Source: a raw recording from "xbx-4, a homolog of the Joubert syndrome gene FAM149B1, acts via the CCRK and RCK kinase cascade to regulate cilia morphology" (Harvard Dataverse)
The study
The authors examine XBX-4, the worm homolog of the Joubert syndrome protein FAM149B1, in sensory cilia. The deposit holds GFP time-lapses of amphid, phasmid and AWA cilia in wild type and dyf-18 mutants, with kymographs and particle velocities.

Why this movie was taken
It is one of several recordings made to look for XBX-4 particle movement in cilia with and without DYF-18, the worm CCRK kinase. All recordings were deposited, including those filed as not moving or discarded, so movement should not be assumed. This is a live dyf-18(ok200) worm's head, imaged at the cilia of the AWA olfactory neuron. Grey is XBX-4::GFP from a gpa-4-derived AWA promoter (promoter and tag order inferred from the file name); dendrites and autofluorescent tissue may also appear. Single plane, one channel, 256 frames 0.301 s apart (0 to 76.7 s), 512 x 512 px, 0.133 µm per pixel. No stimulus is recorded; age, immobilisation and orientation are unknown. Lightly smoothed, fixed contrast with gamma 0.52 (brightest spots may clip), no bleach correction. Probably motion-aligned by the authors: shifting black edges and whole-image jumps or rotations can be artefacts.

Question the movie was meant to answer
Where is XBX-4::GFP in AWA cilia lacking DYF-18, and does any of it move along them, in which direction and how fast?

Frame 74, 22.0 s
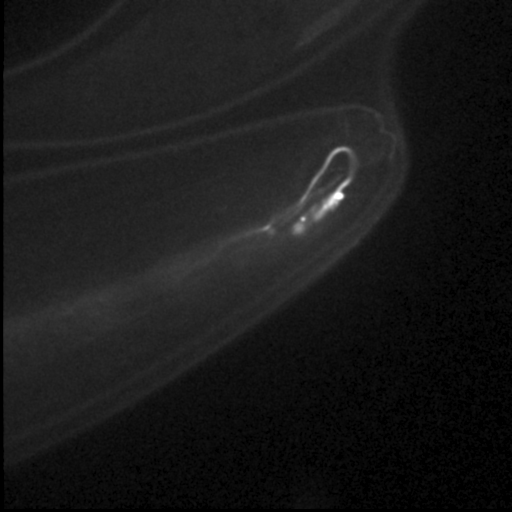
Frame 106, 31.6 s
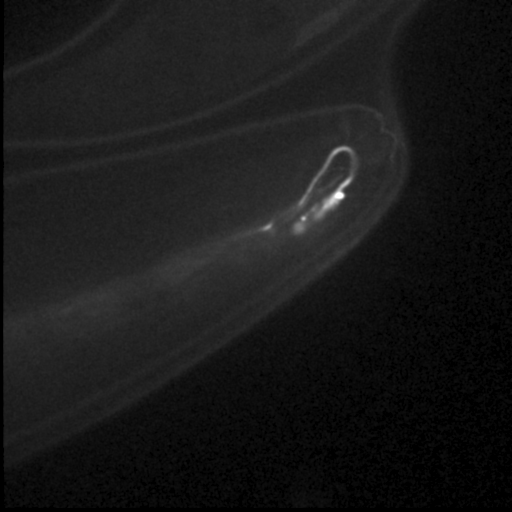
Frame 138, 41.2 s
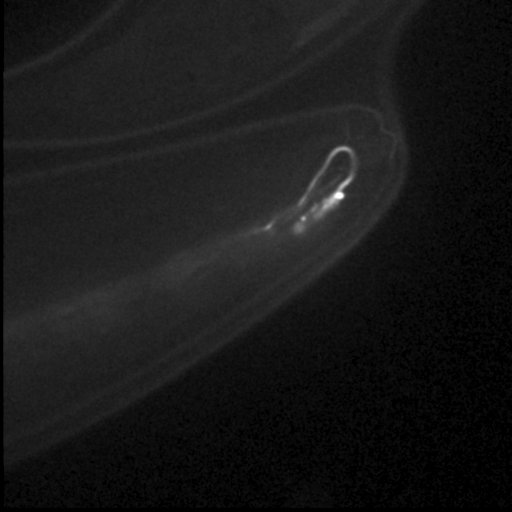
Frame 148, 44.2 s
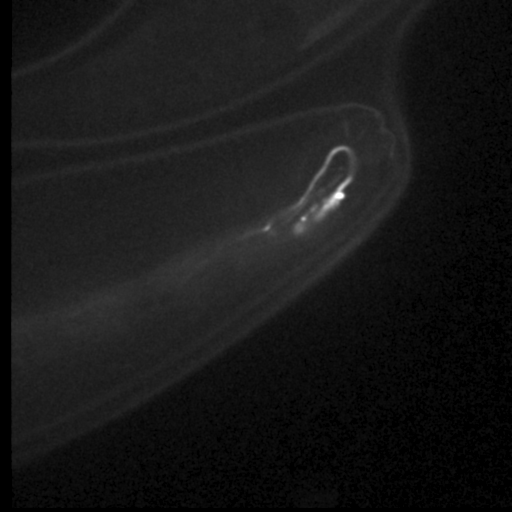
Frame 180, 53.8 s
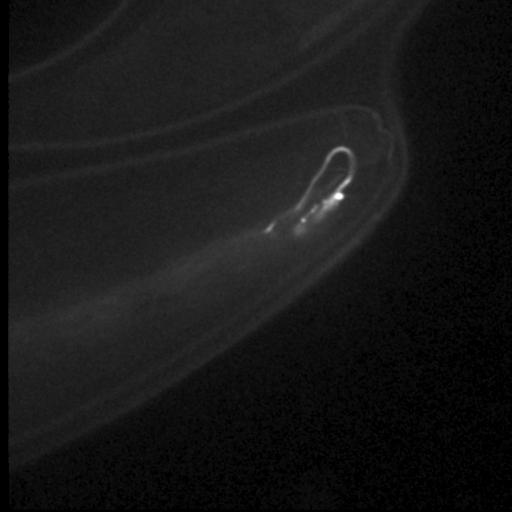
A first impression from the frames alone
The trailing line points backward like a dendrite, so trains crossing the spot may be leaving the cilium. The notes favour reading this line as the far end of an overlong cilium. In the late frames (about 65-77 s) the line sharpens and runs smoothly from the spot toward the rear of the head, merging with the upper edge of a diffuse band that continues for tens of µm. That is the course expected of a dendrite, and no equally clear process leaves the deposit's blob end. If it is the dendrite, the spot is near the ciliary base, the deposit is distal, and the 1.7 µm/s traffic is retrograde. Particles continuing at least 4 µm past the spot (27-30 s) would then be crossing out of the cilium without unloading, which is not how IFT-dynein trains behave at the base elsewhere. If it is cilium, the cilium is exceptionally long and points backward. Either reading is unusual.

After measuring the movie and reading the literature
Backward line is more likely cilium than dendrite
In one mutant worm, particles run along a looped line and back past a bright spot without slowing, but because they start slowly at the bright deposit and speed up as outgoing ciliary traffic does, the line is more likely the far end of an overgrown cilium than a dendrite they are escaping into; no marker of the ciliary base was imaged to settle it.

The test that would decide this, a transition-zone marker with a cell fill, does not exist in the dataset, and the wild-type control for particle direction gave no answer. Which end of the structure is the ciliary base is therefore inferred.

AWA is an olfactory neuron whose branched cilium starts about 15 µm behind the worm's nose. In this dyf-18 mutant the label shows a bright deposit, a loop toward the nose, a return arm, a small spot, and a line trailing backward. The first reader suggested that the line is the dendrite and that particles passing the spot are leaving the cilium.

The line is real and present from the start; it sharpens when focus changes at about 65 s. Particles cross the spot and are followed securely for about 6 µm beyond it, at the same speed before and after, 1.66 and 1.59 µm/s.

The direction of travel argues against the dendrite. Particles leave the deposit at about 0.6-0.8 µm/s and reach 1.6 around the loop; movie 023 repeats this, so 2 of 3 measurable animals. Published outgoing trains accelerate in this way, while returning trains are fast throughout and slow only at the transition zone. The deposit lies 17 µm from the nose, near two wild-type bases at 15-16 µm; the spot is at 20.5. In movie 012 the thick segment carries traffic forward to the nose tip.

Some results weaken this. In 012, rearward particles cross a similar spot but drop from about 1.4 to 0.67 µm/s there; in 023 they run to the spot at 1.48 and essentially end. Crossing without slowing is thus 1 of 3 animals. A base, a tip, a tilt out of the plane or a second process could explain those cases. The slow first stretch is measurable in only half of the focus segments at 9-12 µm, though in all six at 13-16 µm. Continuity of individual trains across the spot is only suggestive.

I put an overlong, rearward-running cilium at about 72%, a second process meeting it at the spot at 15%, and the dendrite at 12%. Focus steps and brightest-pixel sampling could blend adjacent strands near the spot but could not make slanted tracks of one sign in six segments.

Longer cilia in this mutant class are established, and the record says XBX-4 velocities were measured; the source paper could not be opened. What is left is one animal in which fast particles travel along a line reaching about 10 µm from the deposit.

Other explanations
(a) The line is the dendrite, the spot is the base, and trains leave the cilium. For: course, merging with the diffuse band, speed near the published returning value, and the change of traffic at the spot in 012 and 023. Against: slow start at the deposit over about 8 µm, no slowing at the spot in this movie, spot 4-6 µm farther back than 2 wild-type bases, forward polarity of the thick segment in 012. No directed motion was found behind the base in one wild-type movie, but that test had no positive control there. About 12%.
(b) The line behind the spot is another process (partner AWA, or ectopic branch) that meets the first there. For: two strands converge, single plane, ectopic AWA branches occur in IFT mutants, different behaviour at the spot in 012 and 023. Against: same speed on both sides and a 6 s lag. About 15%.
(c) Drift, focus, alignment or averaging. Focus steps make the line sharpen and put horizontal bands in the kymograph. Taking the three brightest of seven offsets across the line and tracing on a movie mean could blend two adjacent strands near the spot, but could not create slanted tracks of one sign in six focus segments. Under 1% for the traffic itself.
(d) The line grows during the movie: not needed, it is present in frames 1-40.

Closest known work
Nearest opened: PMC9391949 (opened): loss of dyf-18/dyf-5 elongates cilia and this cascade sets AWA shape. Same mutant and neuron; no live transport and no text on a cilium running back past its base. It cites Maurya et al. 2019, not found in the open collection.
PMC3112216 (passages): slow-to-fast outgoing and uniformly fast returning trains; other neurons and cargo.
PMC5331336 (passages): returning trains about 1.7 µm/s, slowing at the transition zone; the main test of the reader's claim.
PMC11043347 (passages): components diffuse in the dendrite and start slowly at the base; phasmid neurons.
PMC11593760 (passages): ectopic branches from the AWA periciliary compartment on IFT loss; a structural rival.
PMC11217292 (passages): hyperactive OSM-3 outside cilia, suppressed by dyf-5 loss; not trains crossing a base.
PMC13126320 (passages): xbx-4 loss changes AWA cilia; behaviour only.
Left as new, at most: directed XBX-4 traffic at full speed on a line reaching about 10 µm from the deposit, in one animal.

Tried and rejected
Wild-type polarity control: four hand-picked branch paths gave motion at or near the shuffled null, a few windows marginally outward, and one path doubled back on itself. Wild-type track behind the base: at or near null. Cross-correlation in frames 150-182 was uninformative, and most other pairs missed p=0.05. The diffuse band beyond 39 µm has no consistent directed motion. dyf-18_043 was not usable. My earlier statements that 012 passes its spot at 1.1-1.4 µm/s and that traffic goes 8 µm past the spot in the main movie were too strong and are corrected here.

